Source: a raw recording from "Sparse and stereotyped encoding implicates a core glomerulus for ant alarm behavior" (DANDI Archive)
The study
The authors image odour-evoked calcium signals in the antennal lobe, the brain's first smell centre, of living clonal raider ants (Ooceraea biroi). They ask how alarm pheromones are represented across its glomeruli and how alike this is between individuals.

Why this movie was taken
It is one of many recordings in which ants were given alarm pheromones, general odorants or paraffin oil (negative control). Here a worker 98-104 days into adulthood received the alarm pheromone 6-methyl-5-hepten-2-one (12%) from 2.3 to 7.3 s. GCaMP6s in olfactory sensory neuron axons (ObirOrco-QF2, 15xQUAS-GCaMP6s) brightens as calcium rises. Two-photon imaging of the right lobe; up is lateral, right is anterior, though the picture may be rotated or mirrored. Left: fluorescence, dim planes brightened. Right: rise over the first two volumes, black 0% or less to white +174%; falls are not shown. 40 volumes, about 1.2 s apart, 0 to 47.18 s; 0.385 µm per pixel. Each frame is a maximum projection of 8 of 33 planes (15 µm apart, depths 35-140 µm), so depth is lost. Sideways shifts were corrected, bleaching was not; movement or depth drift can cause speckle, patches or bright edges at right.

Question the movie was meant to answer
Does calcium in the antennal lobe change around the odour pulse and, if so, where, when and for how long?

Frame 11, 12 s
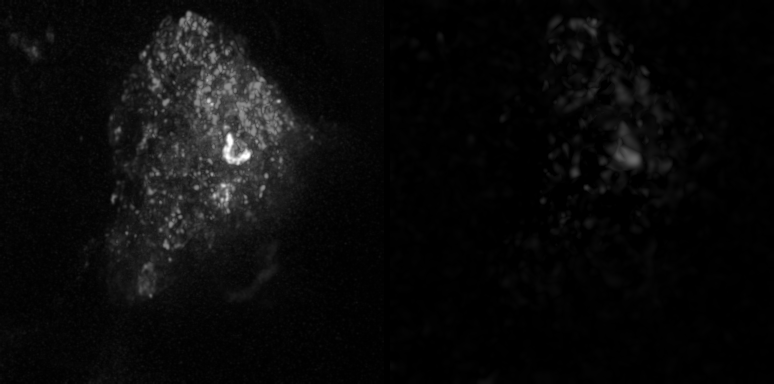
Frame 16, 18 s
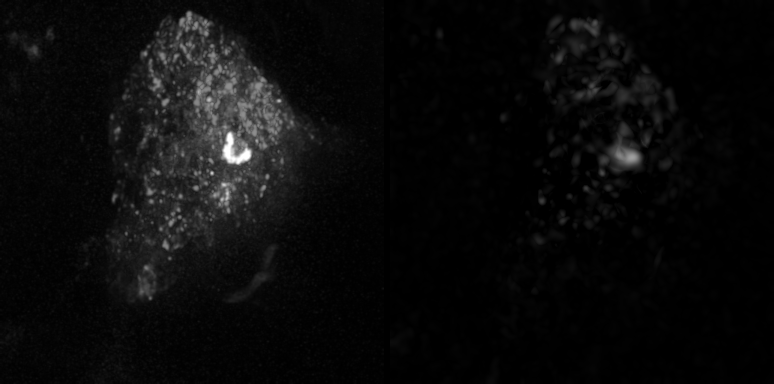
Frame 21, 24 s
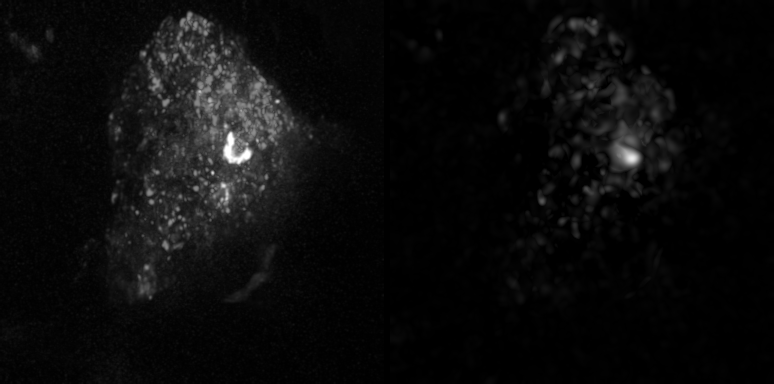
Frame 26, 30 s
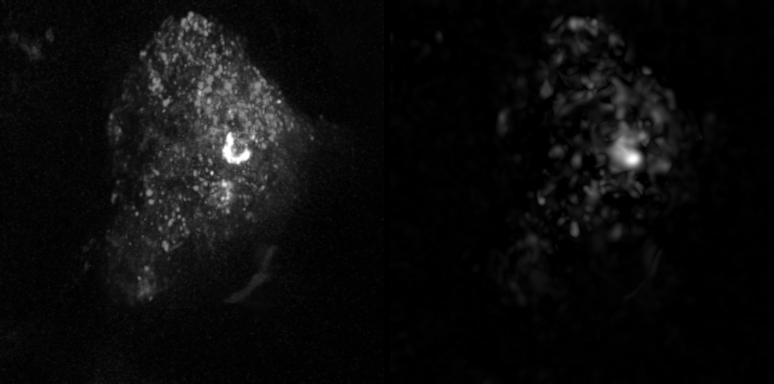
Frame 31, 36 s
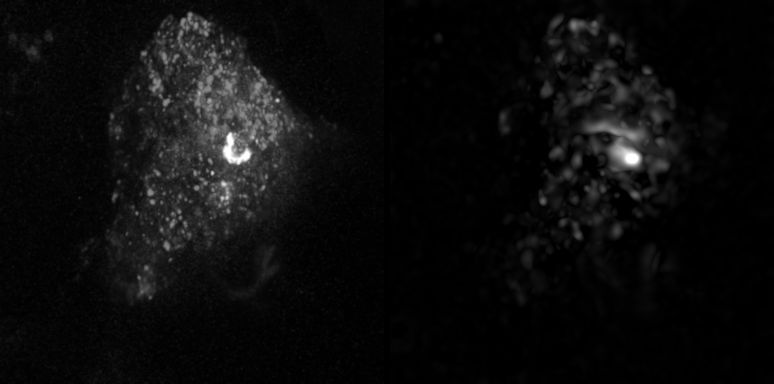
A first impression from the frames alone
One glomerulus stays calcium-elevated for about 40 s after a 5 s alarm-pheromone pulse. Seen: the curved terminals brighten from about 8 s, hold about twice resting fluorescence from about 18 s, and are still raised at 47 s with only about a fifth of the gain lost (values from the notes). Known: GCaMP6s normally decays within seconds, and bleaching would lower the signal, so neither explains a plateau. Inference: calcium entry continues, through lingering pheromone, firing that outlasts the odour, or sustained presynaptic calcium. In one glomerulus this could act as a lasting alarm trace at the first smell relay.

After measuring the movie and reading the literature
Slow, lasting alarm-odour response in one ant glomerulus
After a five-second puff of one alarm pheromone, one spot in the ant's first smell centre brightened late and stayed bright to the end of the recording in 4 of 4 movies from three ants, but whether the odour lingered or the nerve cells kept responding is untested.

What cannot be tested comes first. No paraffin-oil movie, odour sensor, calcium-insensitive marker or antennal recording is available, so the cause of the lasting signal is open.

What is seen is solid. In 4 of 4 movies of 6-methyl-5-hepten-2-one, from three ants, one bright glomerulus in a similar part of the lobe brightens after the nominal pulse, at 8.5-12.1 s, and is still raised at the end. That it is the same glomerulus in each ant is inferred from place and look. In the main movie the clipped left panel rises to about 1.6 times rest and loses about 16% of the gain by the end. The rest of the lobe is flat and 0 of 199 comparison boxes match it. The same ant given 4-methyl-3-heptanol shows no rise (1 of 1 movie), although that movie moves a lot and starts with the glomerulus already bright.

Could the picture-making have produced it? Each frame is the maximum of 8 planes 15 µm apart, so a depth shift can bring a glomerulus in or out. This happens: in the repeat trial F drops when tissue returns toward its first position, and in ant C late brightness tracks the shift. Comparing only frames with matched surroundings keeps the rise early in the main movie (loosely to 36 s), in ant C to 13 frames, and in ant B to 47 s, where 28 of 32 late frames match; in the repeat trial only 3 of 32 do. No comparison box in any of these four movies is as high with the same frame pairs. Drift therefore inflates the plateau but does not make the response. Clipping lowers it; the right panel's largest-plane rule raises it.

The cause is inferred. Late start and late finish fit odour that arrives slowly and lingers, and ethanol on the same nominal timing is up by 4.8 s, but in another ant, at another dose. Against late arrival, a small patch in the repeat trial rises at 4.8 s and fades by about 10 s; it does not repeat in the main movie and is no larger than movement steps. Slow receptors or after-discharge stay nearly as likely: fly sensory neurons can stay raised beyond 15 s after some odours.

The source paper could not be opened. The nearest paper I opened, PMC11265976 from the same group, sums responses over frames 6-40 and reports a slowly declining response in an alarm glomerulus to 3-hexanone. New here are the odour, the post-pulse onset and the length. An alarm trace is untested.

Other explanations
1. Depth drift as whole cause, about 6%. For: planes 15 µm apart; in the repeat trial F falls from about 1.9 to 1.55 when tissue returns toward its first position (frames 29, 40), only 3 of 32 late frames there are matched; in ant C late F tracks loss of match, r = -0.82. Against: matched early rises in the main movie, ant B and ant C; all of rec_16003089; no box in any same-odour movie as high with the same frame pairs. It does inflate size and alter time course.
2. Lingering or late odour, about 45%: see above.
3. Slow receptor or after-discharge, including rebound after inhibition, about 38%. For: odorant- and receptor-specific slow calcium responses exist in flies. Untested here.
4. Presynaptic calcium without firing: possible, untested.
5. GCaMP6s decay: unlikely, since the ethanol response falls below half by about 19 s, though that decay is noisy and not instant.
6. Global brightening or bleaching: rejected.
7. Valve or clean-air response: one valve opening with 4-methyl-3-heptanol gave no rise, but paraffin oil is untested, and that movie starts with the glomerulus already bright and moves strongly.
8. A lasting alarm trace read out by the brain: no behaviour or downstream recording; untested.

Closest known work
Nearest opened: PMC11265976 (passages). Same species, sensor line and set-up; slow decline in one alarm glomerulus, but to 3-hexanone. Left as new: the odour, onset after the nominal pulse, and elevation to the end of a 47 s recording in 4 of 4 movies.
PMC5960692 (opened, passages): fly ORN axons have on, off and prolonged calcium classes that depend on odour; in most glomeruli positive responses reach baseline within 20 s; pulse shape checked by photoionisation detector.
PMC5696509 (opened, passages): fly sensory neurons with slow responses generally not back to baseline within 15 s of recording, depending on odorant and receptor.
PMC4994068 (opened, passages): strong odour gives sustained peripheral firing, sharpened at axon terminals by GABA; on a scale of seconds.
PMC9941220 (opened, passages): clonal raider ant alarm behaviour; nothing on this ketone's time course found.
'Supersustained' (fly larva) and 'ultra-prolonged' (mosquito) responses are remembered, not opened: leads only.

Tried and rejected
Global brightening. A chance bright patch (boxes). Sideways shift (0.5 px or less in the main movie). Clipping: it compresses the rise; pixels kept below 235 still reach 1.3-1.4. Depth drift as sole cause, though not as a contributor. A fast responder in the same movies, to test odour arrival: one candidate patch in the repeat trial, not replicated and no stronger than movement steps, so undecided. My earlier 'late arrival' preference was lowered for that reason.

